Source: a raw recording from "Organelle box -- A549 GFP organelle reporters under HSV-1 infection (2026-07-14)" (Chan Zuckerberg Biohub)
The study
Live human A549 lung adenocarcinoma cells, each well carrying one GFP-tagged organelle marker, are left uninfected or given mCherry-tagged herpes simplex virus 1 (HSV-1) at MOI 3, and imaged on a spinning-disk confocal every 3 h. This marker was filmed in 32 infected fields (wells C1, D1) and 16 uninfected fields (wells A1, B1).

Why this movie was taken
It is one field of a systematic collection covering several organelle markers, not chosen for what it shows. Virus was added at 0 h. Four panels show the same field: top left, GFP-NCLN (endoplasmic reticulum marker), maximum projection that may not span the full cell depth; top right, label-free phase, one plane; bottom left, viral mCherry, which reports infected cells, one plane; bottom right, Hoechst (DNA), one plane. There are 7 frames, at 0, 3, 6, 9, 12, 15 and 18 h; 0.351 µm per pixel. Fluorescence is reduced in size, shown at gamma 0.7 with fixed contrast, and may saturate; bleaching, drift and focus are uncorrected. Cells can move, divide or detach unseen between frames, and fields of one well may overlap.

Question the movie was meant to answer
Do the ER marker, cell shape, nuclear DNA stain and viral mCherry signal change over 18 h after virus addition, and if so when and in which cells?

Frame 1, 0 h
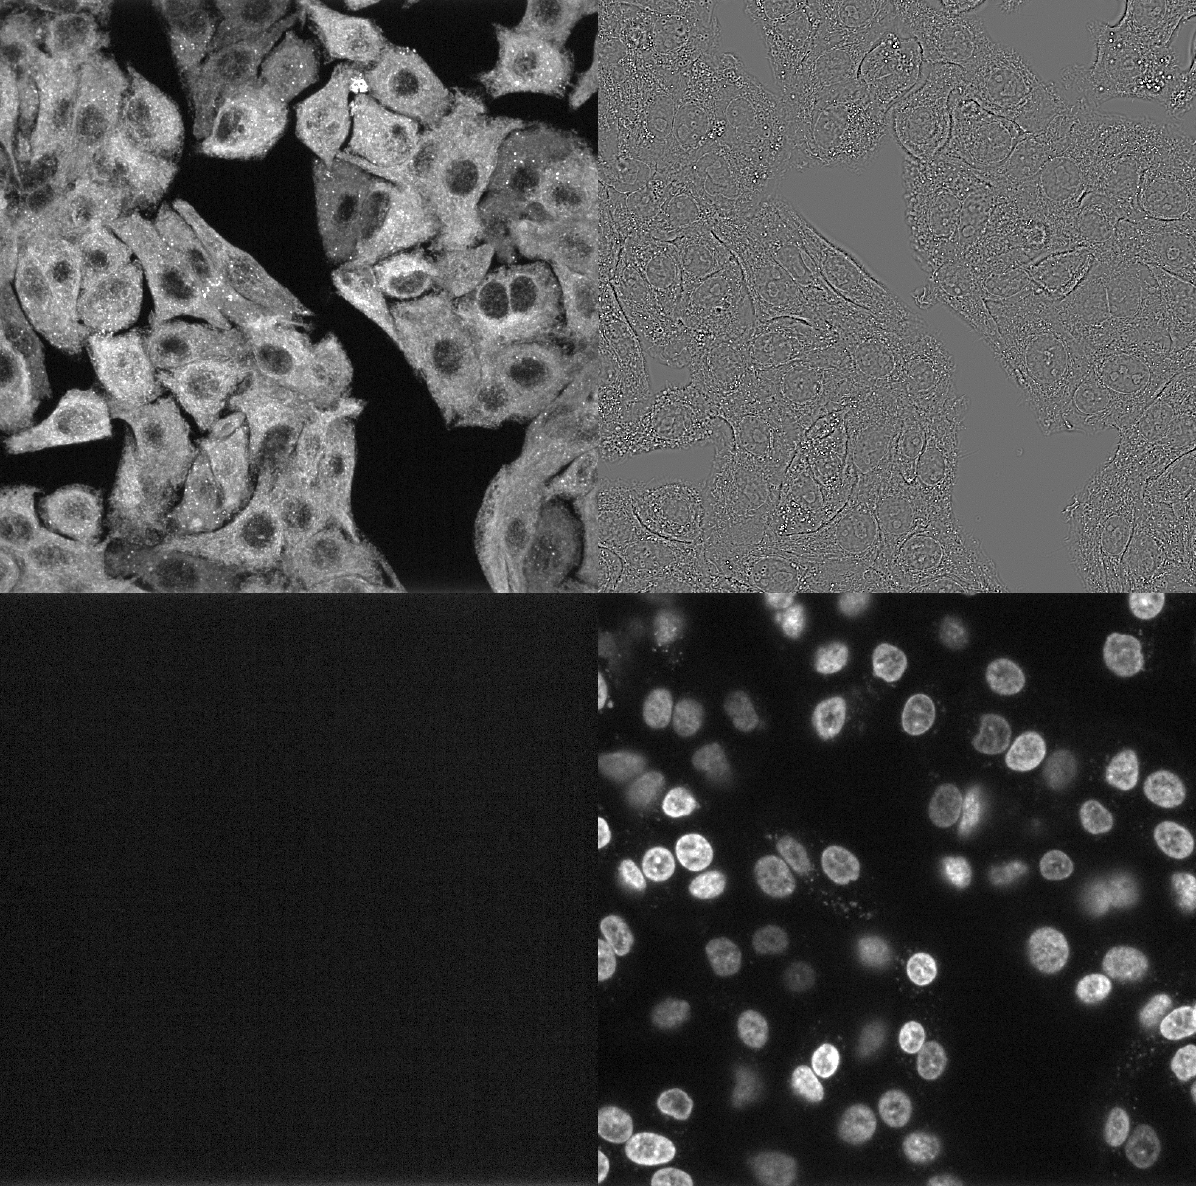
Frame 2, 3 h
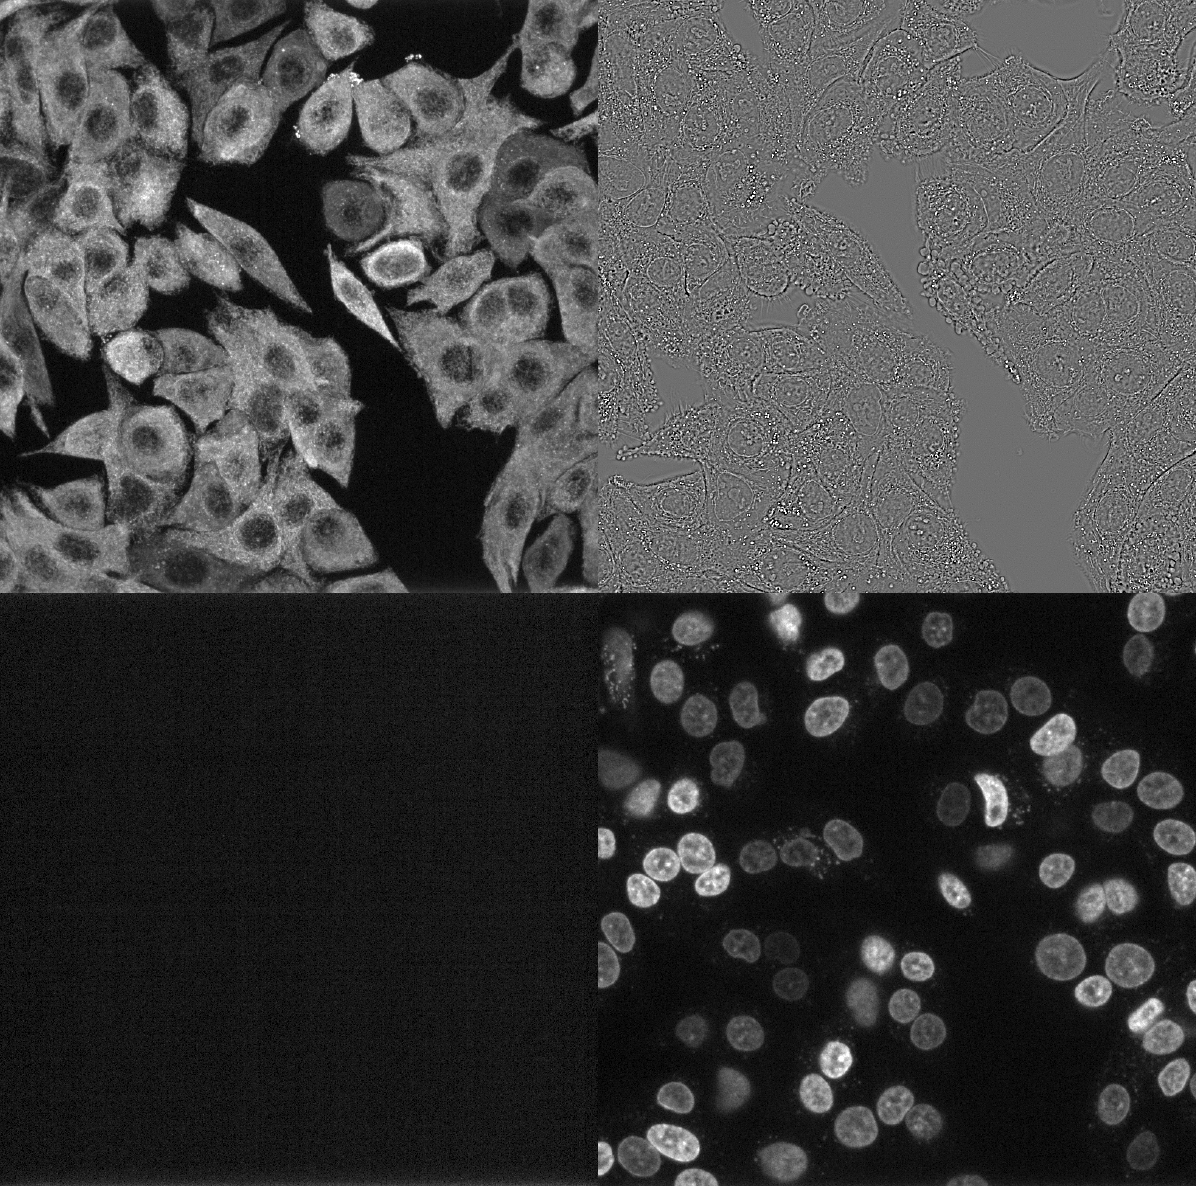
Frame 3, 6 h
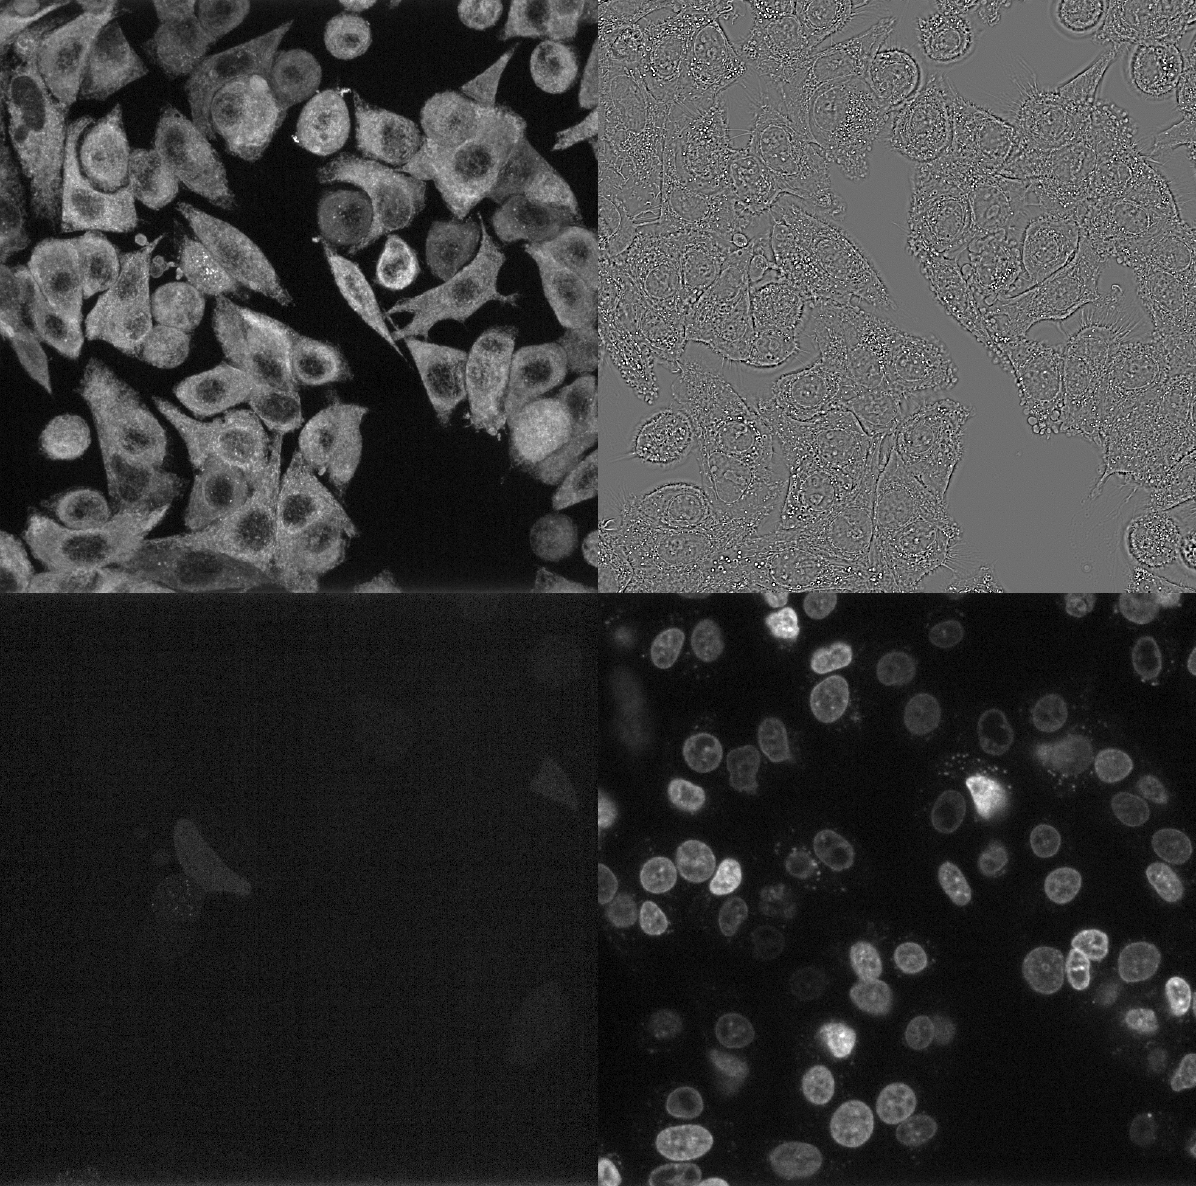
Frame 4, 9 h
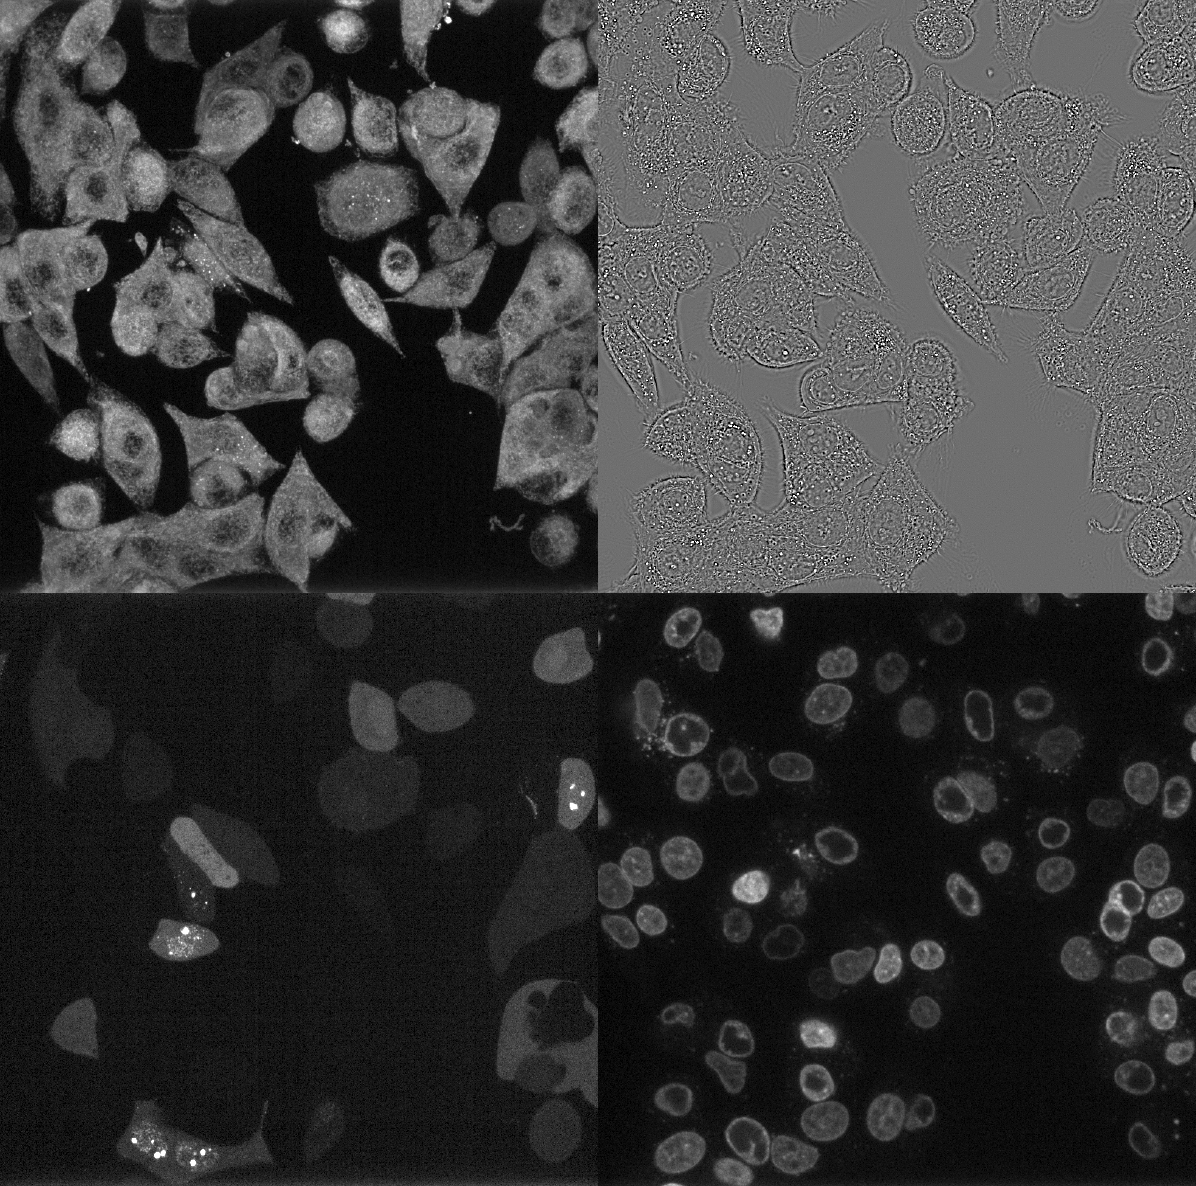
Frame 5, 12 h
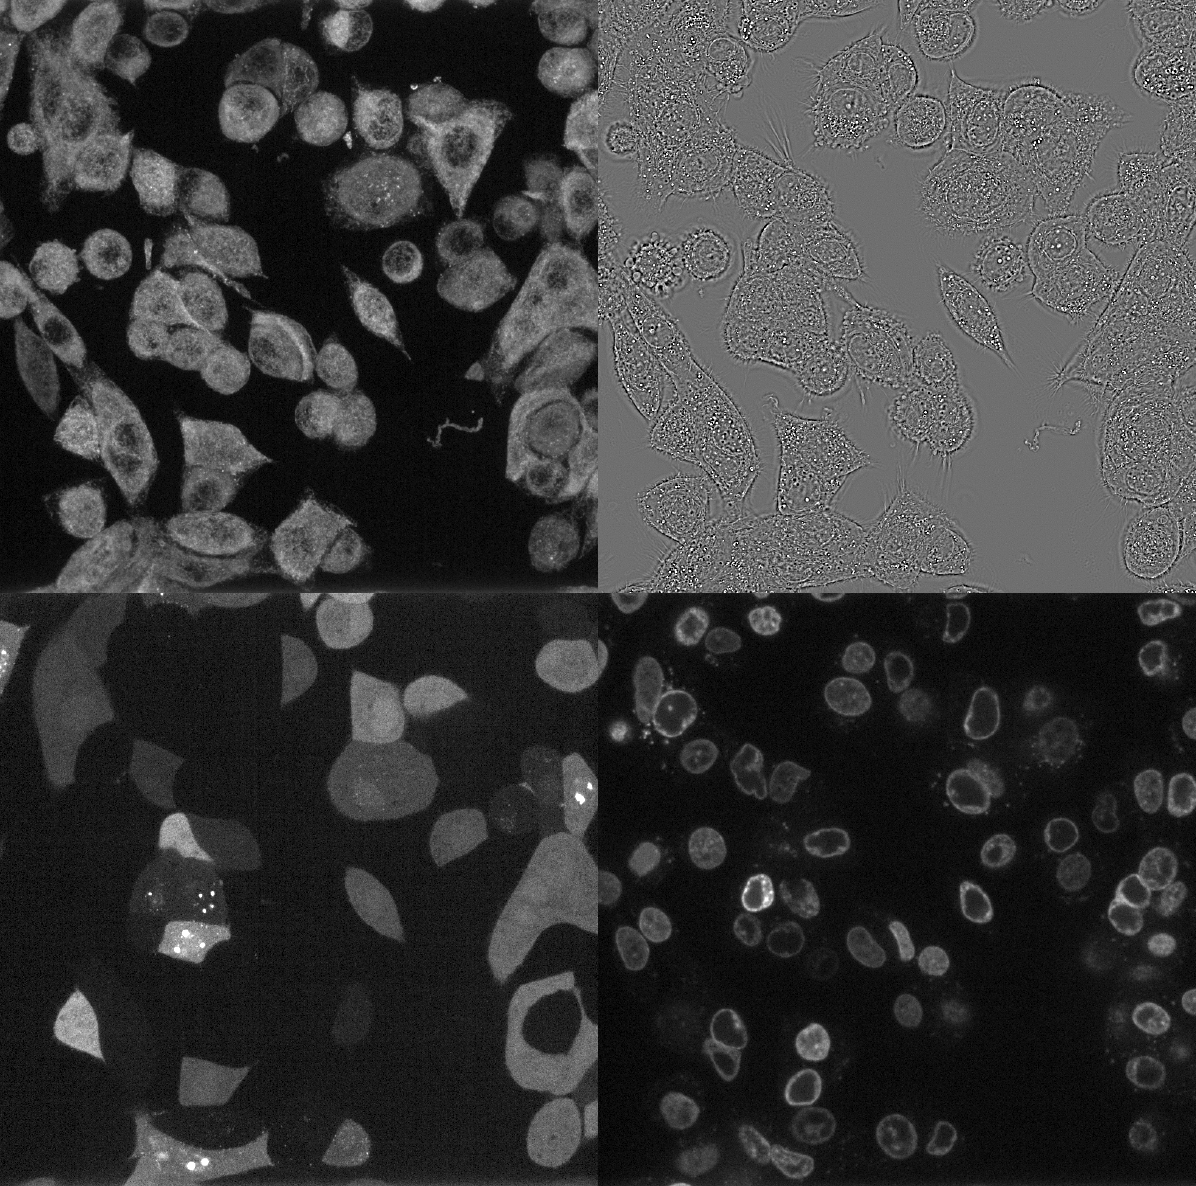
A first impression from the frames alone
Cells contract in an early wave before mCherry appears, and contraction stops as viral expression becomes widespread. Seen: cells retract and round at 3-6 h, when no cell or only about eight faint cells show mCherry. Cover falls from about 73% to 48% by 12 h and then holds, while reporter keeps rising to about three-quarters of nuclei. Per the notes, uninfected fields spread instead. Established: HSV-1 remodels the cytoskeleton, but published accounts disagree on whether immediate-early or late viral products are needed. Inference: an entry, tegument or immediate-early trigger, or a signal released by infected cells, could act on the whole sheet, so reporter level would not predict shape. Medium change or inoculum toxicity remain alternatives.

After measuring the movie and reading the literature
Many infected-well cells shrink before viral reporter appears
In four filmed fields of lung cells given herpes simplex virus, 35 of 88 tracked cells with no visible viral reporter at 6 h had already lost over a fifth of their area, against 2 of 48 uninfected tracked cells, but why they shrink was not tested.

What cannot be decided comes first: the dataset has no described mock inoculum, inactivated virus or expression blocker, and frames are 3 h apart. The trigger and mechanism of the contraction are untested.

What is seen is solid at field level. ER-marked cover in the main field falls from 80% to 66% at 6 h and 52% at 12 h, then holds, while mCherry-positive nuclei go from 5% at 6 h to 83% at 18 h. All four infected fields opened contract and neither control does. Of 88 tracked cells still reporter-negative at 6 h, 35 had fallen below 0.8 of their starting area, against 2 of 48 uninfected tracks. Loss is greater beside gaps.

The first reader's account needs narrowing. Half the loss comes after 6 h, and cells already red at 6 h shrank more often (13/22) than negative ones. Cells with onset by 9 h had shrunk in 24 of 41 cases, against 9 of 34 with onset at 12-15 h, so shape does partly foretell reporter. Yet the never-positive group, 15 of 35, breaks that order. Among cells negative at 6 h the link is weak and depends on cutoff, and the peak of loss one frame before onset clearly survives correction only at the lowest cutoff. Reporter-positive cells also lost area at 9-12 h, so contraction does not simply stop at onset.

Processing could contribute. GFP is a maximum projection of ER, not plasma membrane: phase footprint is unchanged at 3 h in both C1 fields, so part of the early loss is ER and cell body withdrawing from a thin margin. Phase cover does fall later in all four infected fields. mCherry and Hoechst are single planes, so dim signal or cells out of plane can pass as reporter-negative. Full tracks cover 110 of 249 starting nuclei, and watershed areas are noisy where cells overlap. I sampled 4 of 32 infected and 2 of 16 control fields. Bleaching and drift do not explain a fall seen only in infected wells.

The best inference is familiar HSV-1 rounding starting before a lagging reporter, helped by the link between shrinkage and chromatin margination in negative cells. The novel alternative rests on 26 of 35 never-positive cells ending small. Against it, 10 of 48 uninfected tracks did too, Hoechst dims in these cells as in positive ones, and reporter was still rising. One such crop shows a dying cell.

The record reports no shape result. The nearest paper opened shows half-maximal impedance loss at 4 h with a related herpesvirus. What remains new is the same-cell timing, which is modest.

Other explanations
1. Contraction without productive infection (entry, tegument, abortive infection or a signal from neighbours), about 20% as main cause, about 45% as contributor. FOR: 26/35 never-positive cells end below 0.8, median rim ratio unchanged at 0.96. AGAINST: uninfected tracks also end below 0.8 in 10/48; Hoechst in the never group falls to 0.41 at 6 h, as in positives (A1 population medians about 0.69), so they may be slow infections or share an inoculum effect; reporter was still rising after 15 h; no significant link to nearest positive cell (rho 0.21, p=0.22, n=35).
2. Inoculum or medium effect, about 12%. FOR: no mock inoculum described; early, edge-biased, includes never-positive cells; extra Hoechst dimming. AGAINST: shrinkage partly ordered by later onset. Not excluded.
3. ER withdrawal, or projection and plane effects, about 8% as main cause, larger as contributor. FOR: phase footprint flat at 3 h in both C1 fields. AGAINST: phase cover falls by 12 h in 4/4 infected fields and rises in both controls' 0-to-18 h comparison.
4. Release or pulling by neighbours: untestable at 3 h spacing.
5. Drift, bleaching, cell loss: under 5%; controls dim too while cover rises.

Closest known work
NEAREST: PMC5381265 (opened): impedance of cells infected with feline herpesvirus 1, a relative of HSV-1, drops with rounding, half-maximal at 4.0 h at high MOI in wild type, while mock keeps rising. Same: early population-wide loss of spreading. Differs: other virus and cells, bulk readout, no alignment to each cell's reporter. 
PMC6249643 (opened): HSV-1-GFP in HeLa, MOI 10, cytopathic effect from 8-10 h; HSV-1 sampled at 0 and 8-16 h only, no alignment to reporter. 
PMC5215335 (opened): pUL7-pUL51 stabilises focal adhesions and delays rounding; mutants, fixed cells. 
PMC10385634 (opened): ICP4-linked Rap1b and actin remodelling by 6 h; possible mechanism, no contraction measure. 
PMC6570482 (opened): abortively infected single cells; passages read do not address shape. 
PMC10374626 (opened): single-cell HSV-1 state in HeLa and A549, bystander p-ERK; passages read do not report this. 
PMC5850386 (opened): cytoskeleton review. PMC2882321 (opened): ICP0 and microtubules; no rounding words matched. 
LEFT AS NEW: only the same-cell comparison of area loss with HSV-1 reporter onset, and shrinkage of reporter-negative cells.

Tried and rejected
Sheet-wide wave wholly independent of infection progress: not favoured, since early-onset cells shrank more often (24/41 vs 9/34 for onset 12-15 h), but not excluded, as the never-positive group (15/35) does not fit the order. Neighbour-distance effect: no significant relation, low power. Pure ER retraction: partial only. Claim in my draft that positive cells stop contracting at onset: narrowed, because positives still shrink at 9-12 h. Saturating phase thresholds discarded; defocused B_1_2 frame 2 excluded from tracking. No same-cell report found in ten title and abstract searches.

